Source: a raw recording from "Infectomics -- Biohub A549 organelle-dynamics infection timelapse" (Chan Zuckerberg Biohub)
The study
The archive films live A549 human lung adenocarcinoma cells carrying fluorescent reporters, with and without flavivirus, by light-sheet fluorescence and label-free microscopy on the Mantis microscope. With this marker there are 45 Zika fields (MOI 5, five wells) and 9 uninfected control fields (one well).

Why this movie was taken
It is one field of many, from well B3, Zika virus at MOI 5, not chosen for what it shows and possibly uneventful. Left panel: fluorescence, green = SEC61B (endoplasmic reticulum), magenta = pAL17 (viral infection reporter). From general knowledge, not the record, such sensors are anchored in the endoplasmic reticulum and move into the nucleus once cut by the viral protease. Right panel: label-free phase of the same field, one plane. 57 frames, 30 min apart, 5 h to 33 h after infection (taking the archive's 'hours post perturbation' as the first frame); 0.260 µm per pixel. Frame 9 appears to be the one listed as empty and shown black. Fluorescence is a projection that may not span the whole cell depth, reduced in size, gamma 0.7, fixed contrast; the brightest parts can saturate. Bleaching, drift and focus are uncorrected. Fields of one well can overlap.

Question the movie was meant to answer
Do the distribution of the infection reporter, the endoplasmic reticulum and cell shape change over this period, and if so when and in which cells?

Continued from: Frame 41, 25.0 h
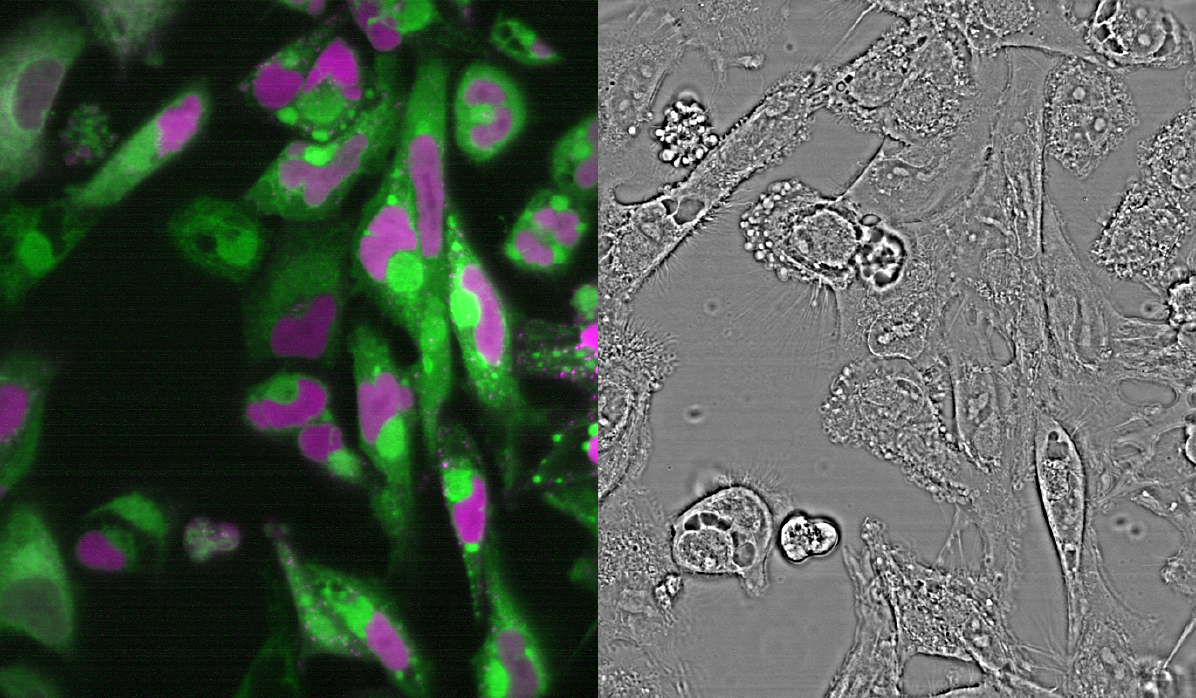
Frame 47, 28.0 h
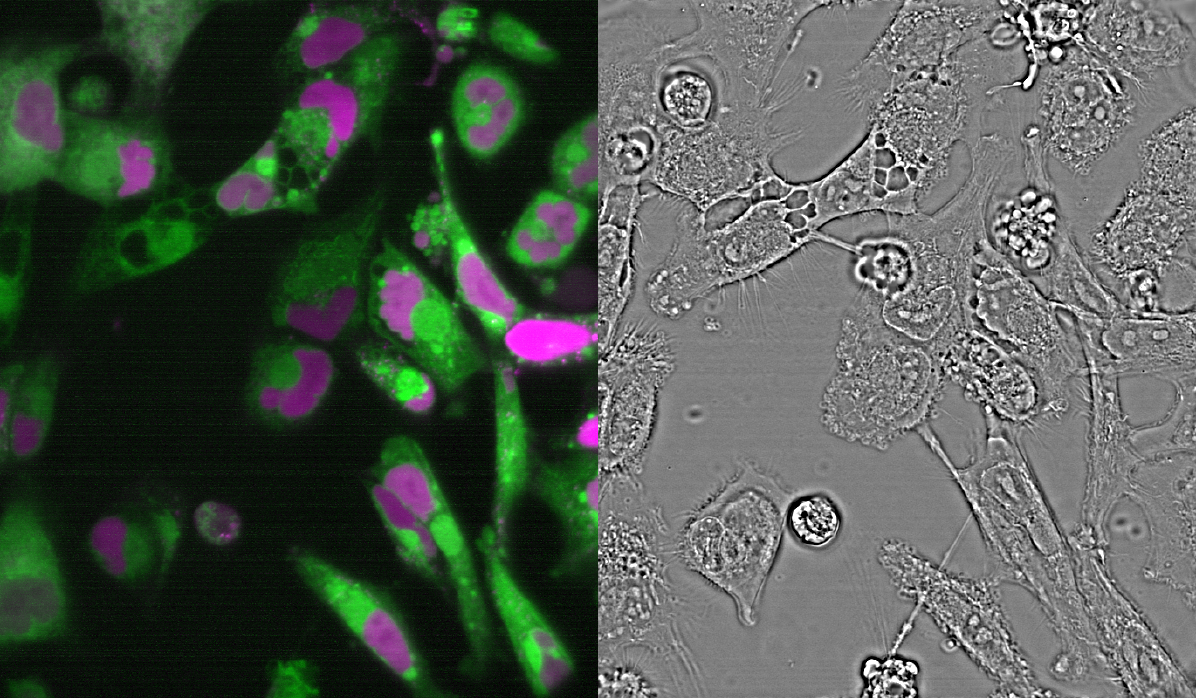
A late cell now shifts its reporter. The broad upper-left cell, pale-nucleus and ER-labelled until 25 h, takes its nucleus from about 0.8 to 1.8 times its perinuclear ER by 28 h without dividing, nuclear signal rising by roughly three quarters as ER reporter falls. Late protease cleavage fits this well; the lower-left broad cell may be starting the same change. The upper-left corpse compacts into a ball within an ER-free hole in the shifting cell, probably engulfed or pressing into it.

Clear compartments are forming within or along at least one cell, reviving the viral-vacuolation idea I weakened at 20.5 h. In the upper column, spaces spread from 26 h, and by 28 h a foam-like group lies in cytoplasm partitioned by SEC61B strands. This fits ER-derived vacuoles, although the chain extending left may include gaps between stretched cells.

Death continues too. The long mid-column cell keeps a smooth nucleus until 27 h, then its nucleus shrinks and the cell becomes blebs by 28 h, fitting apoptosis; another cell blebs at the top. Compact SEC61B masses persist against nuclei as cells move. One indented nucleus stretches and by 27 h leaves a fragment in the trailing process, suggesting strong mechanical strain. The small cell beneath it shrinks as its nuclear reporter becomes patchy, perhaps early injury. The extremely reporter-rich cell migrated in already bright.

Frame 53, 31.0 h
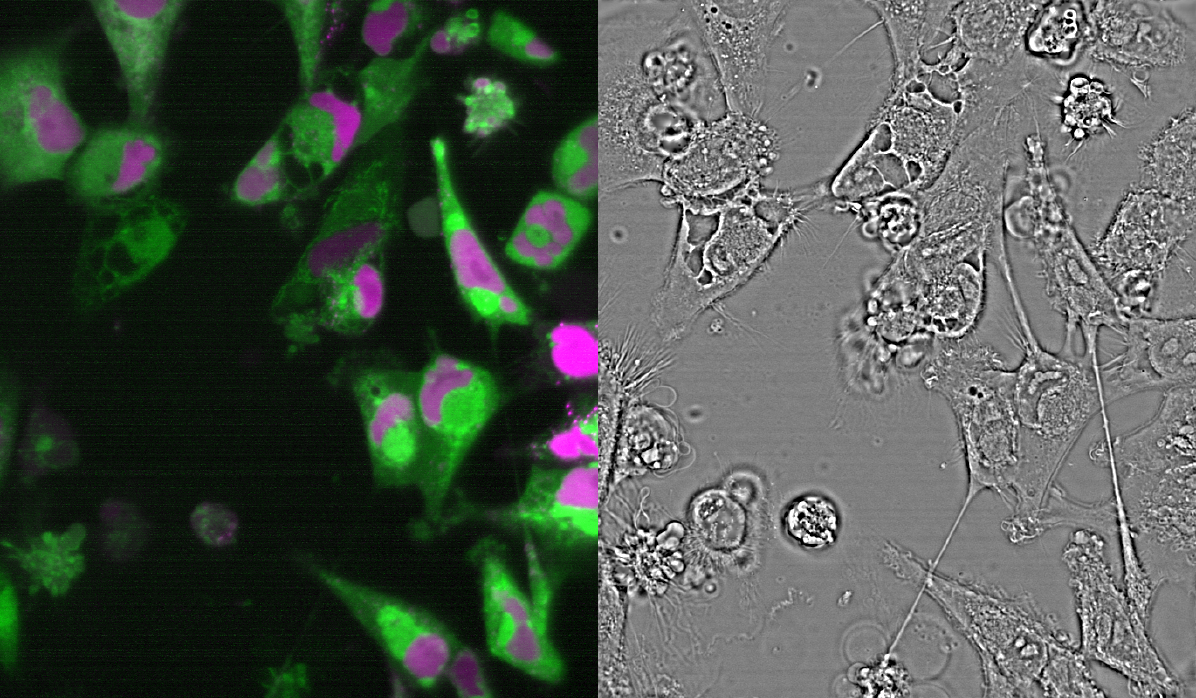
Cell death now dominates, striking nuclei of different shapes. The upper-right cell, its nucleus curled around ER, turns into a blebbing cluster by 28.5 h. The lower-left broad cell, with a smooth, pale nucleus, follows by 30 h; shortly before, its weak reporter had become nuclear rather than ER-dominated, so it was probably infected late. The apparent cell-in-cell survivor rounds at 30 h, then becomes a bubbled ghost that loses most SEC61B and reporter, suggesting membrane rupture. The kidney-nucleus cell in mid-column is intact at 30.5 h but gone at 31 h; faint SEC61B fragments and blebs nearby suggest abrupt collapse.

The broad upper-left cell survives while its reporter keeps leaving the ER, its nucleus now nearly three times its perinuclear ER. Cleavage therefore does not bring immediate death.

The case for vacuolation strengthens: SEC61B now outlines several voids inside the pale-nucleus cell at the left of the column, matching clear phase compartments, while the foam beside it has coarsened, perhaps by fusion. Zika-driven ER swelling is plausible, but unproven.

The small cell I suspected of injury survives beside a neighbour, its nucleus now a brighter crescent; compaction could explain that gain without cleavage. Below, a smooth nucleus becomes indented by its ER mass as its cell shortens, supporting mechanical deformation.

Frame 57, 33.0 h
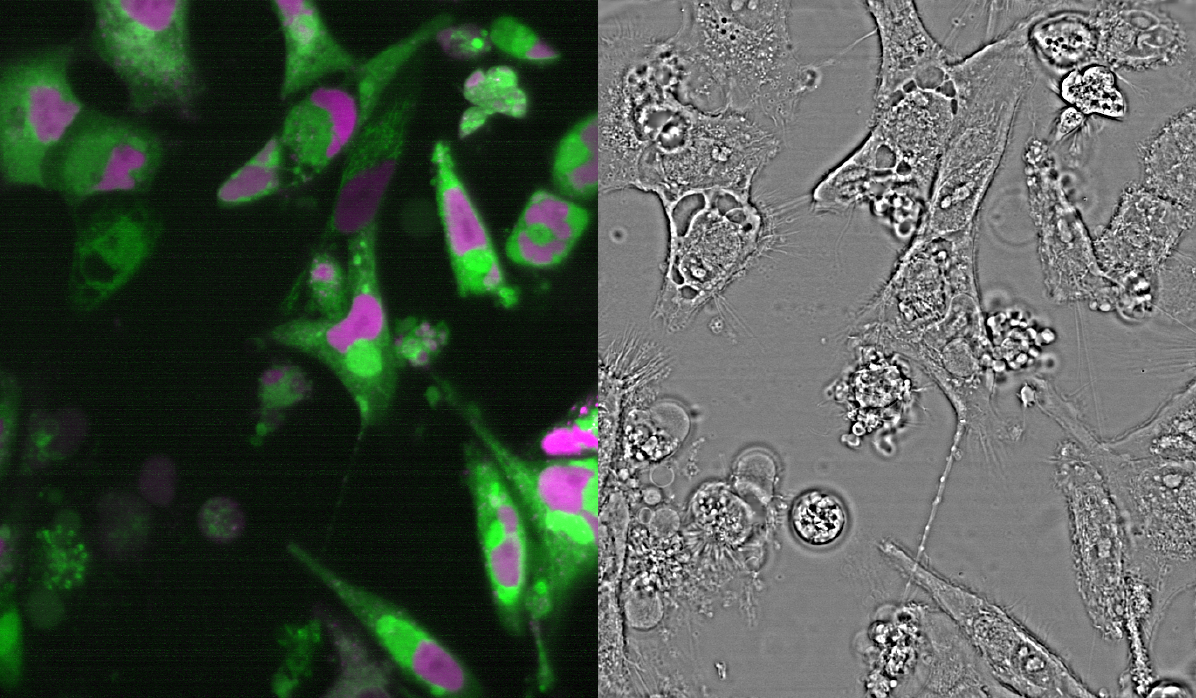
Cell death continues. In the mid-column pair, the right-hand cell keeps its crescent nucleus wrapped around a large, compact SEC61B mass through 32.5 h. By 33 h a blebbing cluster with fragmented reporter and ER lies beside its partner, so collapse took under about 30 minutes, fitting apoptosis. The partner survives with a compact ER body of its own, so compaction alone does not set the time of death. Its nucleus was already about four times its perinuclear ER in reporter, so its modest brightening more likely reflects rounding and thickening than new cleavage. The broad upper-left cell is the true late shifter, its nucleus now also about four times its ER.

The clear compartments shrink or partly close in both vacuolated cells, with neither dying. This reversibility weakens my case for progressive, lethal Zika vacuolation. The small crescent-nucleus cell now has a much smaller nuclear reporter area, renewing the suspicion of injury.

Over the movie, reporter transfer to nuclei, ER compaction and death all develop. In three uninfected fields the reporter stays in the ER, compact ER bodies are almost absent and the cells spread towards confluence, which points to Zika, though those fields share one well. Lobed nuclei also occur in the uninfected fields, so lobing alone is less specific.

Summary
These A549 cells move their infection reporter from ER to nucleus, reorganise their ER, and then die in growing numbers. At 5 h reporter overlaps a granular perinuclear ER, with some nuclear signal of the kind uninfected cells also show. From about 8 h, non-dividing nuclei gain reporter while their ER loses it: in tracked cells the nucleus goes from roughly 0.5 times the perinuclear ER at 5 to 7 h to 1 at 9.5 h and 2 to 3.5 at 16.5 h. This fits the viral protease releasing an ER-anchored sensor; in other work a similar sensor began to shift about 8 h after dengue infection (PMC9640912).

From 8.5 h SEC61B gathers into compact juxtanuclear masses, many pressed into kidney-shaped or lobed nuclei. Cells still crawl, and several divide between about 10 and 23 h; reporter-filled nuclei release it at mitosis and refill within 30 to 60 minutes. Deaths, mostly apoptosis-like, begin at 16 h and dominate after 28 h. By 33 h corpses surround the few survivors.

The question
Yes. Reporter: most reporter-positive cells in the column shift between about 8 and 12 h and continue to about 16 h, but not in step. A broad upper-left cell keeps reporter in its ER until 25 h, then shifts by 28 h; a lower-left one shifts just before dying at 30 h. A few cells carry almost no reporter and cannot report cleavage. ER: compact masses appear from 8.5 h, also in reporter-poor cells. Shape: early changes are migration and division; rounding and blebbing follow from 16 h.

In three uninfected fields (one well) the nucleus stays near 0.5 to 0.6 times the ER to 33 h, compact masses are almost absent and cells spread towards confluence. Two other Zika wells show the same shift and compaction, so both are probably caused by Zika. Early nuclear reporter and lobed nuclei also occur without virus and are not specific.

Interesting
1. Mitosis separates free from anchored reporter. Filled nuclei release and reimport it, whereas the upper-left cell divides at 16 h and stays pale, then shifts at 25 to 28 h without dividing, so it held uncleaved sensor. Good confidence; test with an uncleavable sensor and cleavage blots. Why it was late (late infection or slow replication) is unknown.

2. Nuclei fold around persistent ER masses of about 40 to 130 µm², and some smooth as the mass shifts or thins. Zika's main replication compartments are perinuclear ER clusters of 50 to 300 µm² that form without microtubules or actin (PMC10754076), so these are good candidates; ER surrounding a centrosome-Golgi region is the alternative. Test by staining double-stranded RNA, NS3, centrosome and Golgi, and by depolymerising microtubules. At least two cells that died had shifted reporter about six to ten hours earlier, one of them after a compact ER body had thinned.

3. Clear compartments grow in or along upper-column cells from 26 h, then partly shrink by 33 h without those cells dying. They may be ER-derived vacuoles, macropinosomes or gaps under retracting edges. Low confidence on origin; test with fluid-phase dextran, a plasma-membrane dye, z-stacks and electron microscopy.

